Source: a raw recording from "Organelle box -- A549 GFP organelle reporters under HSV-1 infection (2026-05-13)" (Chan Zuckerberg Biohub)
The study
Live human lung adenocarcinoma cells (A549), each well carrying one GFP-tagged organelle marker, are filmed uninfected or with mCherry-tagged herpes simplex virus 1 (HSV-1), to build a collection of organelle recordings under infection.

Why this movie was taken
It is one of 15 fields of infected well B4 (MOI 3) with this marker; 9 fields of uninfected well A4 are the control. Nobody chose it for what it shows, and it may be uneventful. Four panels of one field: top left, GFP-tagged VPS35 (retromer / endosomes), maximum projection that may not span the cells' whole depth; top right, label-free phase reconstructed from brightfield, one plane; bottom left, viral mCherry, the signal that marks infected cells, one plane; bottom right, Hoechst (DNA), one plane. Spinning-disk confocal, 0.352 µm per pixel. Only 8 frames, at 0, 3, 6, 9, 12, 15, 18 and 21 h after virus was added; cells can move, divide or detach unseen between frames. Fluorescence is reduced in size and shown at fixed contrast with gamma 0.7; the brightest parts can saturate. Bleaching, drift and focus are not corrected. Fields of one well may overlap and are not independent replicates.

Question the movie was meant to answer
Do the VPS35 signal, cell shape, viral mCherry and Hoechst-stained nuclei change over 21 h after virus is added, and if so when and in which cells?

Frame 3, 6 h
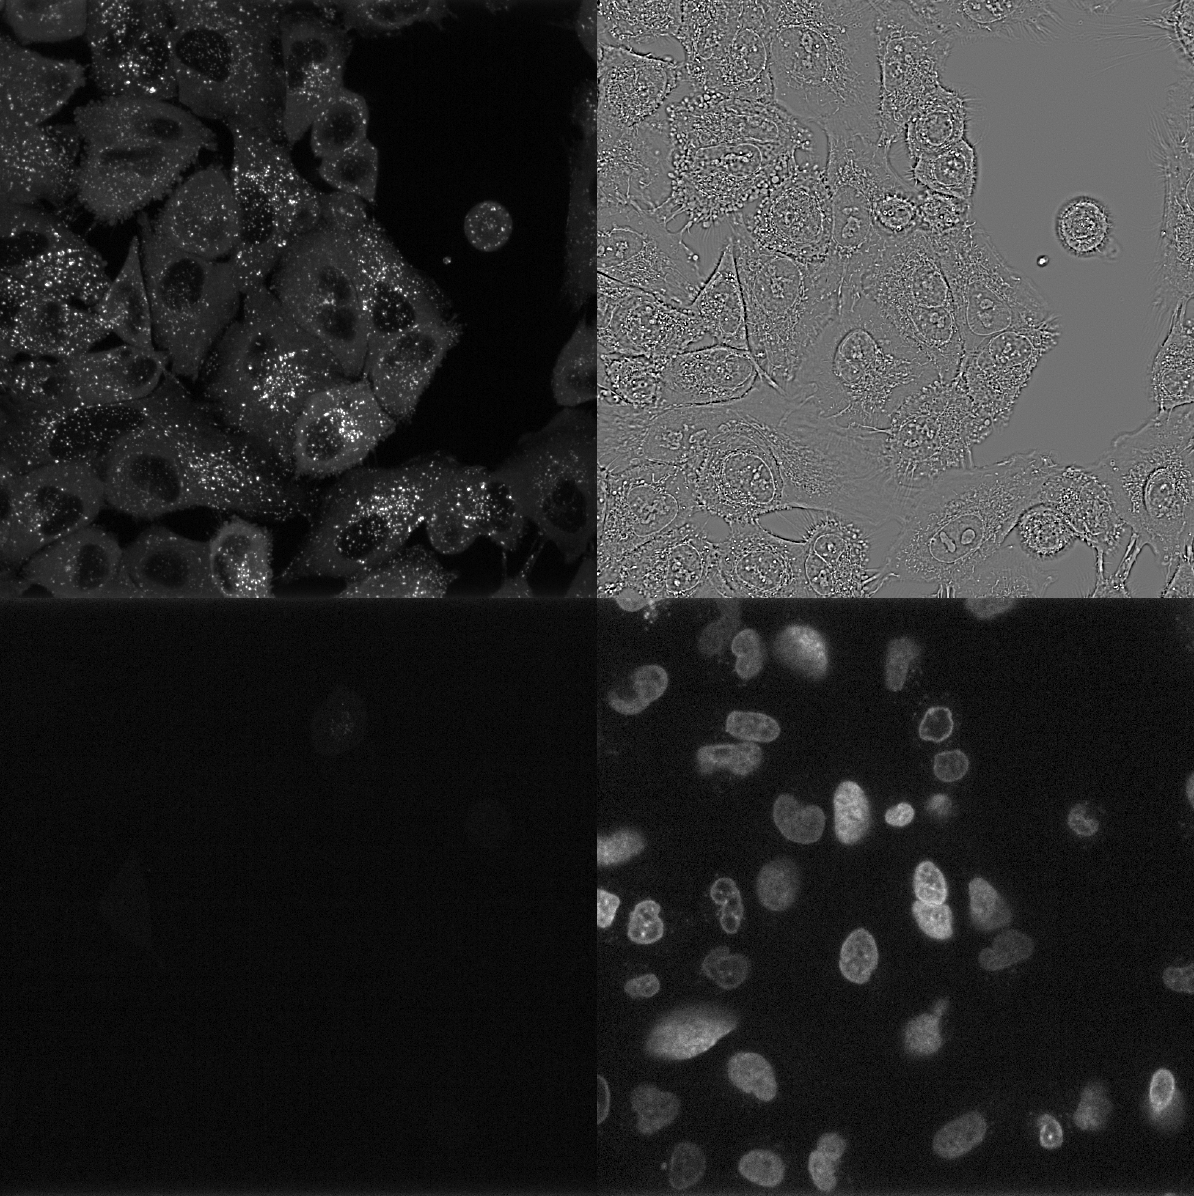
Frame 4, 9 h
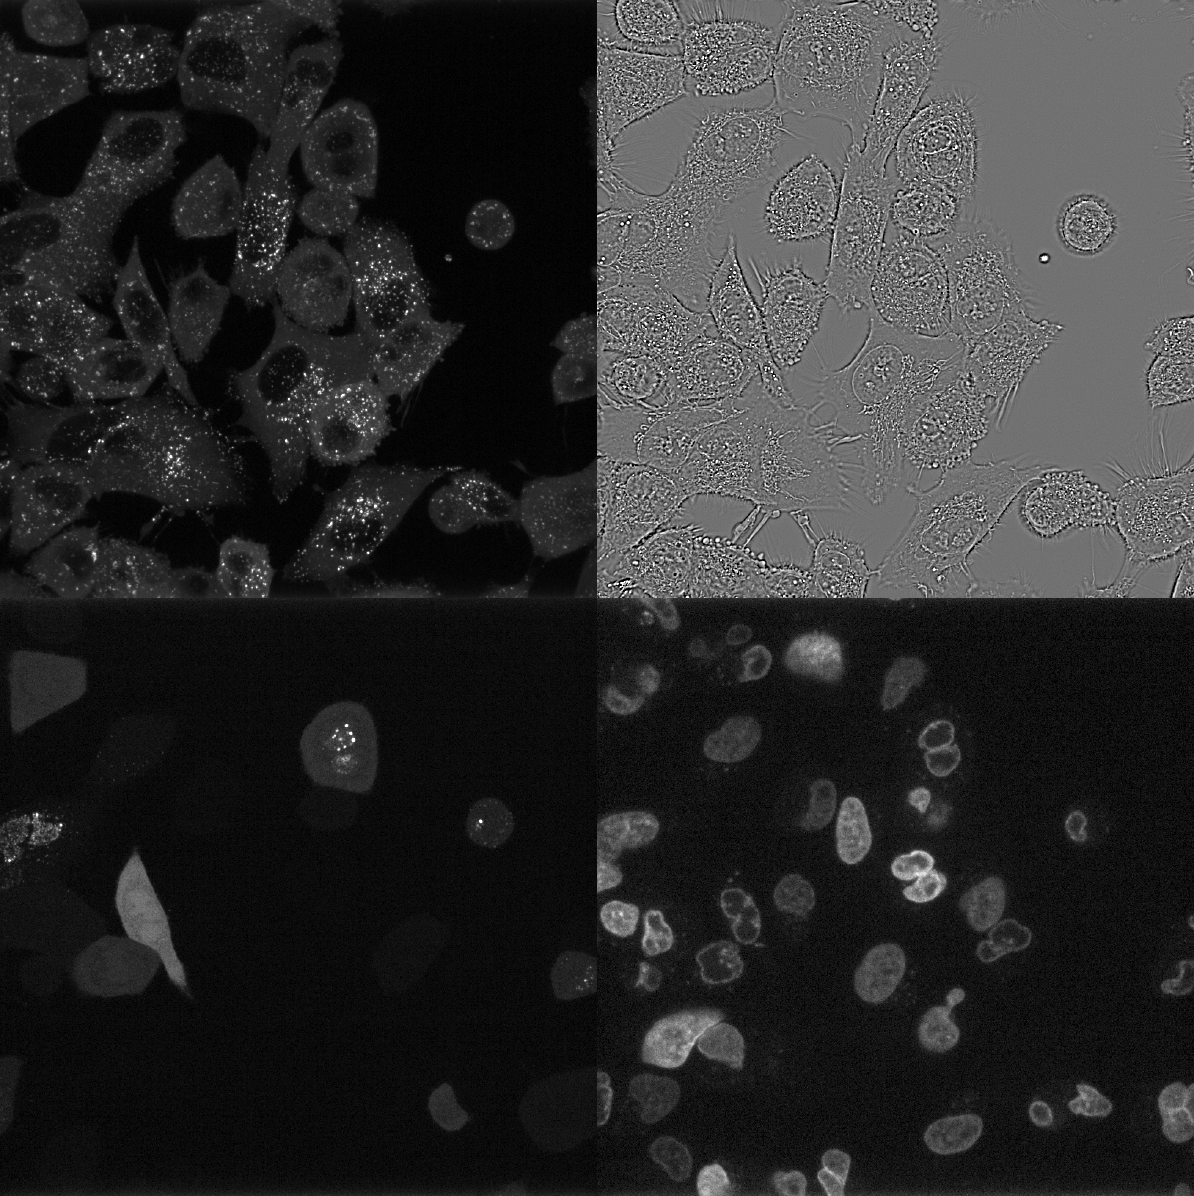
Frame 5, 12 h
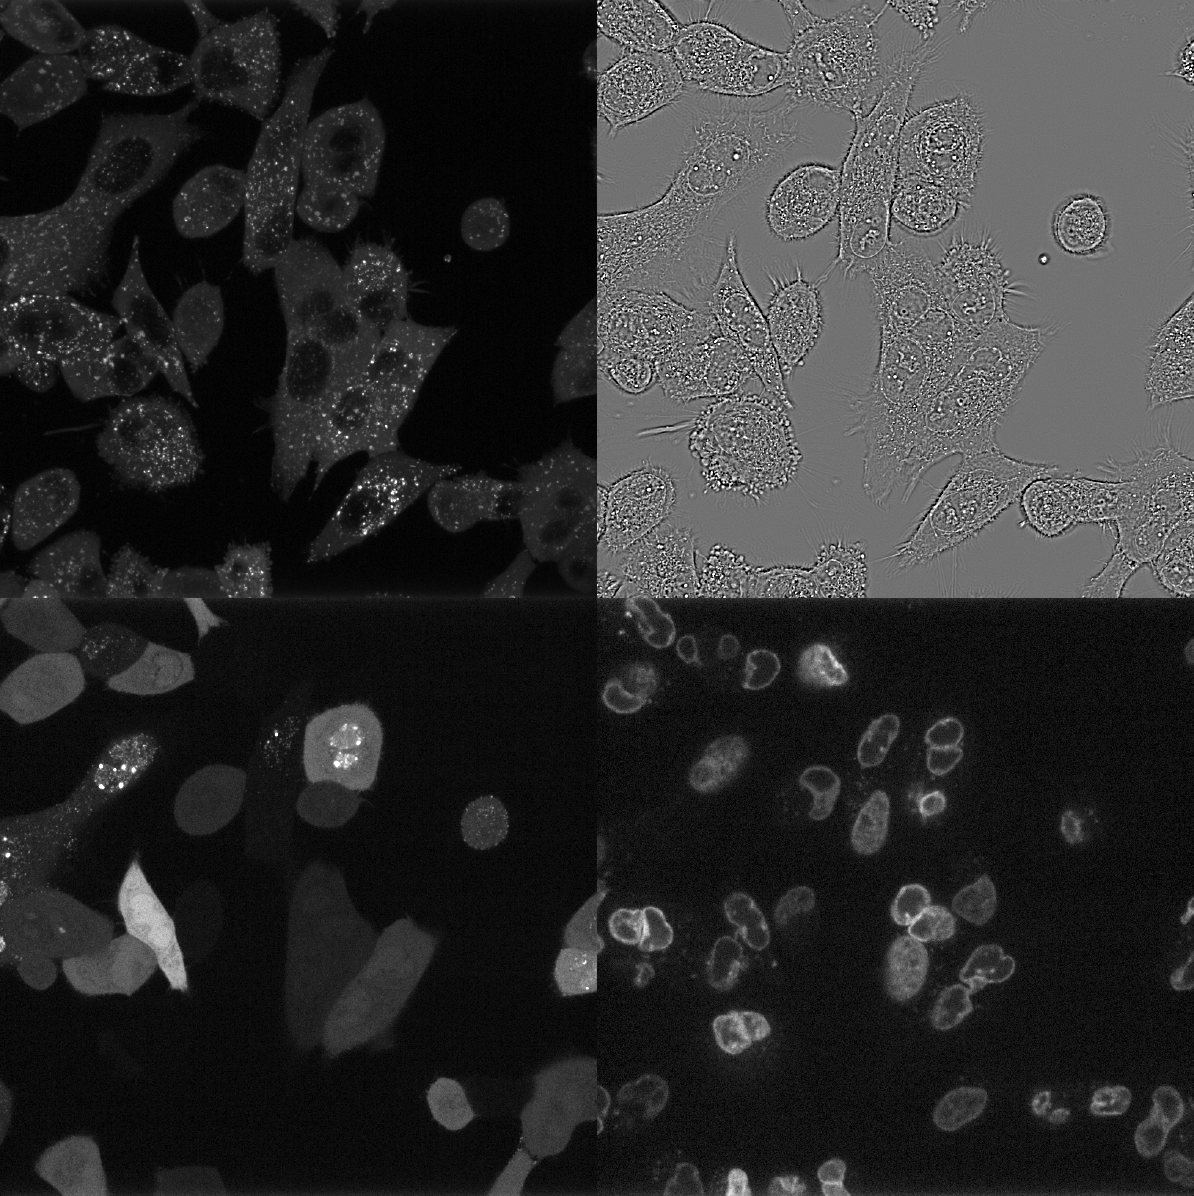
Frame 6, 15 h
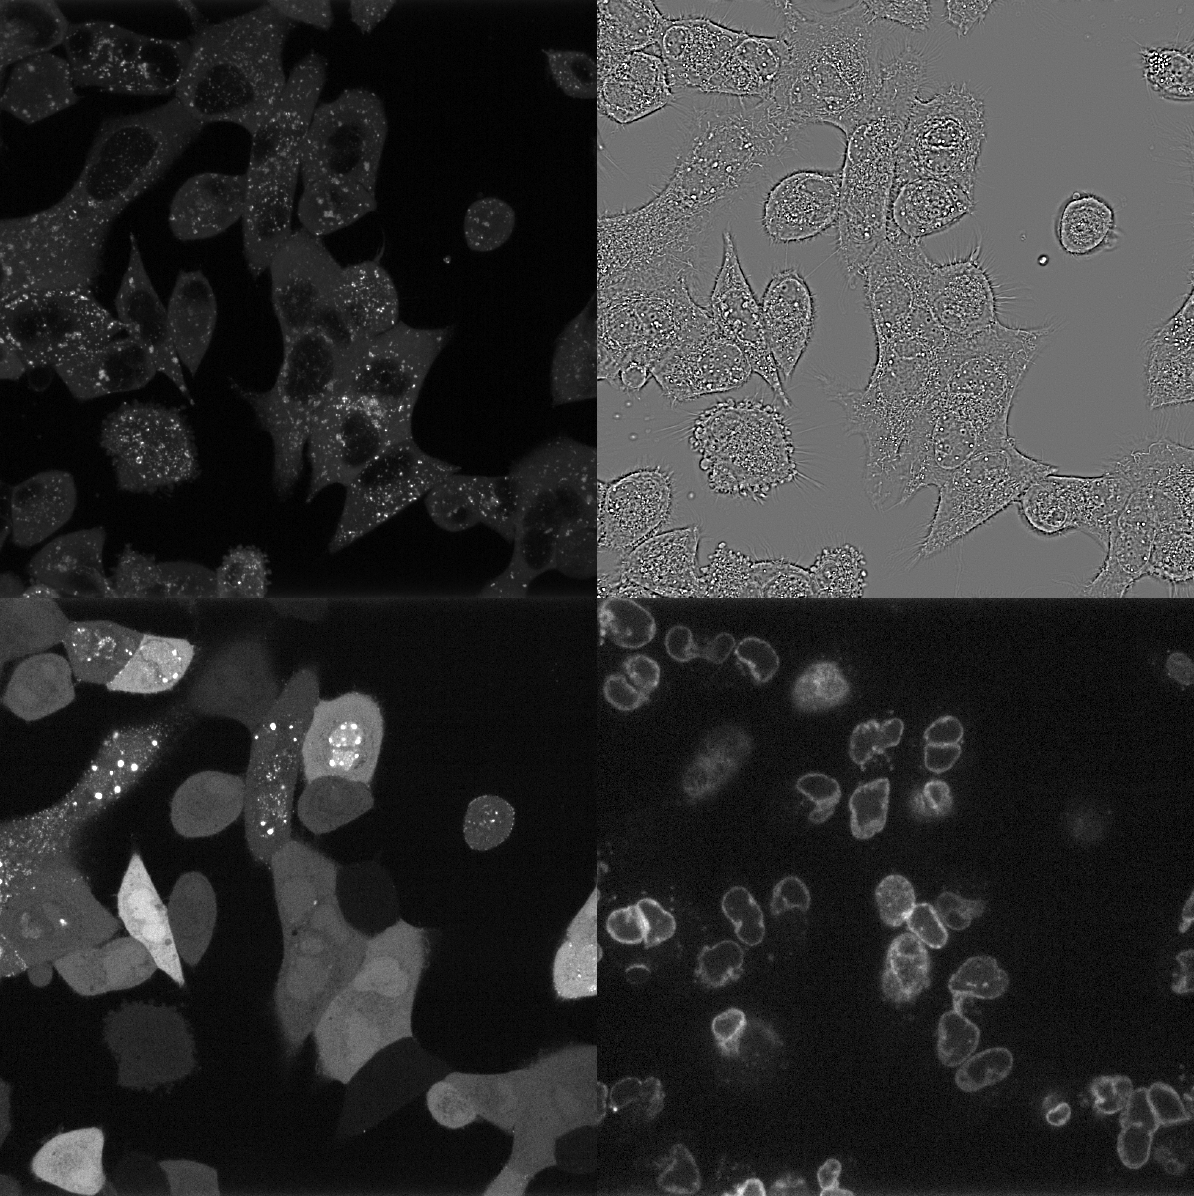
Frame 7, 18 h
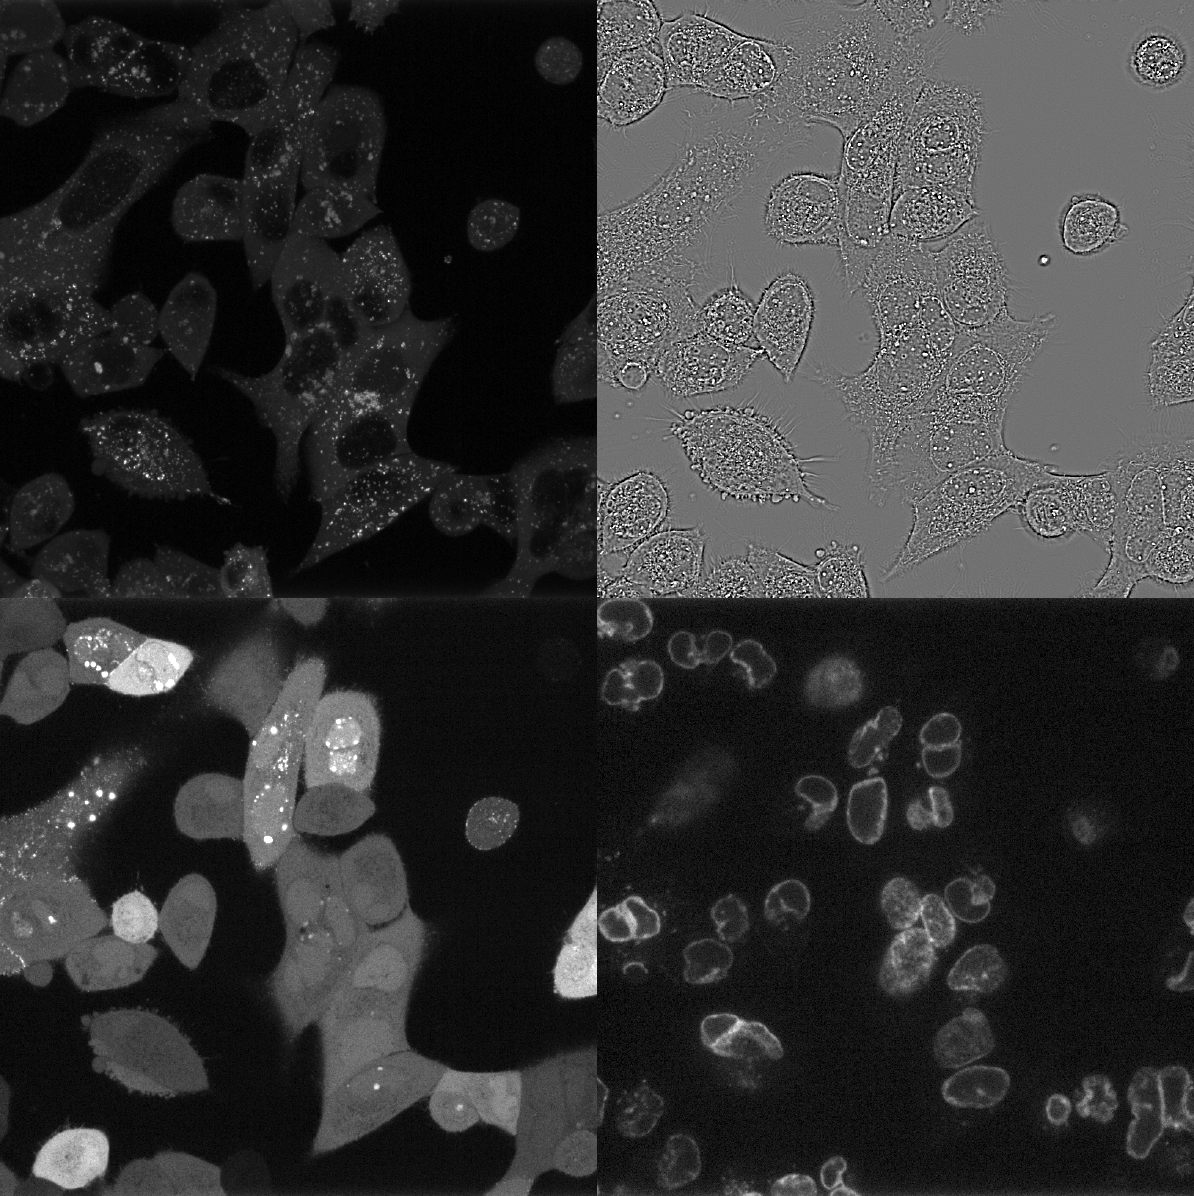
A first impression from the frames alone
Two mCherry patterns: granule-rich with little diffuse signal, or diffuse with few or no granules. Seen: the left spread cell and the granular upper-left cell carry many bright granules over modest diffuse mCherry. The triangular cell reaches one of the highest diffuse levels with no obvious granules. In the elongated cell, granules at 12 h precede strong diffuse signal at 15-18 h, so granules are not simply a product of high expression. Established: some fluorescent VP26 fusions form nuclear aggregates. Inference: cells may differ in infection stage, in the form of the reporter (fused or cleaved/free) or in viral genotype within the stock. The reporter's identity is not given.

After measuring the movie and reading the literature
Viral red label clumps in only some cells
In lung cells infected with a red-tagged herpes virus, about a third of 70 tracked nuclei (25) gained bright red granules, usually by the first 3-hourly image in which they were red, while about half (35) stayed smooth or nearly so at similar brightness, though the exact split depends on the detection setting.

Cells in this HSV-1 infection show the viral mCherry in two ways. In one, bright granules appear, mostly first inside the nucleus, as the cell turns red; they become fewer and larger, and later puncta lie in the cytoplasm. In the other, mCherry fills nucleus and cytoplasm evenly, with few or no granules.

What could not be tested comes first: the construct, mCherry z-stacks, capsid staining and plaque purity are not available, so the cause is open. Part of the claim also fails. Granular nuclei do not carry less diffuse signal (297 v 307 at 21 h), and the classes are not clean.

Of 70 nuclei tracked to 21 h in four fields, 25 became granular, 35 stayed smooth, 7 were mixed and 3 never turned red. Granules were present by the first red frame in 13 of the 14 tracks where onset was caught, and 18 of 25 kept them in every later frame. Of the smooth tracks, 22 of 35 were red for 9 h or more. Over four detection settings granular tracks ranged 22-33 and smooth 23-39; at the loosest, 5 of 19 gained granules 6-9 h late and spot number rose with brightness at 18 h (rho 0.37). The control gave 1 spot in 243 nuclei. All infected fields share one well.

That granules are not simply a product of high expression stands for the named cells: 8 spots at median 24 in the edge cell, 28 at 34 in the elongated cell, none visible at 669 in the triangular cell.

Stage alone is a poor explanation: smooth nuclei also have Hoechst at the rim compared with uninfected nuclei, as replication compartments cause, though granular ones have more at 21 h (p=0.03). The single plane matters more than I first allowed: smooth nuclei are less sharp at 21 h (p=0.008), not at 12-18 h. Resizing and saturation can hide faint or late granules, so 'smooth' means without large bright granules.

The granules resemble the VP26-fusion aggregates seen in a time-dependent fraction of nuclei (PMC3432071) and reviewed as dead-end clumps. That identity is inference; the record says mCherry fills cells. Why cells split is unresolved: mixed reporter forms about 40%, variable aggregation of one fusion about 35%. Granular nuclei do not cluster once near neighbours are excluded.

The granular half is known; only its tracking beside smooth cells was not found in what I read, and the split may merely reflect the reporter.

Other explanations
1. One fusion virus, aggregation switching on in some cells for reasons of cell state, dose or capsid partners (about 35%). For: published VP26 fusions aggregate in only some cells; VP26 cannot enter nuclei alone; mixed tracks and late granules. Against: little link to diffuse level at three of four settings (rho -0.17 to 0.29), and 22 of 35 smooth tracks stay so for 9 h or more.

2. Infection stage as sole cause (under 10%). Against: granules usually come by the first red frame, and smooth nuclei have rim chromatin (rim/core 0.99-1.11 v 0.56-0.82 uninfected; 26-40% above 1.2 v 0%). For: at 21 h the ratio is higher in granular nuclei (1.25 v 0.99, p=0.03, uncorrected; one of five time points, one of four fields reversed). Focus differences may affect this ratio.

3. Single plane or focus hiding granules as main cause (about 10-15%). For: smooth nuclei are less sharp at 21 h (p=0.008). Against: no sharpness difference at 12-18 h (p=0.36, 0.14, 0.11); 31 of 54 smooth nuclei at 12 h are as sharp as the median granular one. Not excluded cell by cell.

4. Resizing and fixed display: single capsids or faint small granules may be lost, so 'smooth' means no large bright granule; saturation can flatten late granules.

5. GFP bleed-through or autofluorescence (<3%): control clean; nuclear granules not green.

6. Endosomal or lysosomal mCherry: at most a minority of late cytoplasmic puncta (VPS35-positive 8-14% v 3-12% shifted).

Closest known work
Nearest: PMC3432071 (passages opened): tagged HSV-1 VP26 forms nuclear aggregates in a subset of cells (GFP-VP26: 25% of nuclei at 6 h, 70% at 10 h), depending on tag, cell type and progression. Same: nuclear aggregates in some infected cells. Differs: fixed cells, known constructs; the passages read do not describe a lasting smooth, cell-filling class. Left as new: only the side-by-side tracking of granular and smooth nuclei in live cells.

PMC4664988 (passages opened): review; 'assemblons' are dead-end capsid-protein aggregates that scale with expression and fluorescent-protein dimerisation; also covers recombination between homologous fluorescent proteins in HSV-1. Differs: here little link to diffuse level at most settings.

PMC5773220 (passages opened): uses an mCherry-VP26 HSV-1 strain; VP26 cannot enter nuclei alone; replication compartments push chromatin to the rim. No two-pattern live tracking in what was read.

PMC5977239 (passages opened): VP26-mNeonGreen HSV-2; puncta plus 'occasionally' whole rounded cells without distinct fluorescence. Closest mention of a diffuse class; not followed in time.

PMC6570482 (passages opened): ICP4-YFP goes diffuse, foci, cytoplasmic foci as stages. Differs: most smooth nuclei here do not progress to foci.

PMC9241892 (passages opened): mRFP-VP26 capsids and checking of stocks by plaque fluorescence. PMC2913958 (seen in search only): mutated VP26 gives nuclear capsid aggregation.

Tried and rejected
First spot detector (6x MAD per nucleus) missed visible granules in the edge cell (0 found) and was dropped. The second, median-background detector fired on cell edges and was dropped. The white top-hat detector found the named granular cells and gave 1 spot in 243 control nuclei; four settings were then compared, with 0 spots in 194 control nuclei at 6-21 h at each. A check crashed on formatting and was rerun. Apparent clustering of granular nuclei at 18-21 h (p=0.012, 0.001) vanished when neighbours within 45 px were excluded (p=0.51, 0.22). mCherry-VPS35 overlap was near chance. Last search was refused: quota used.

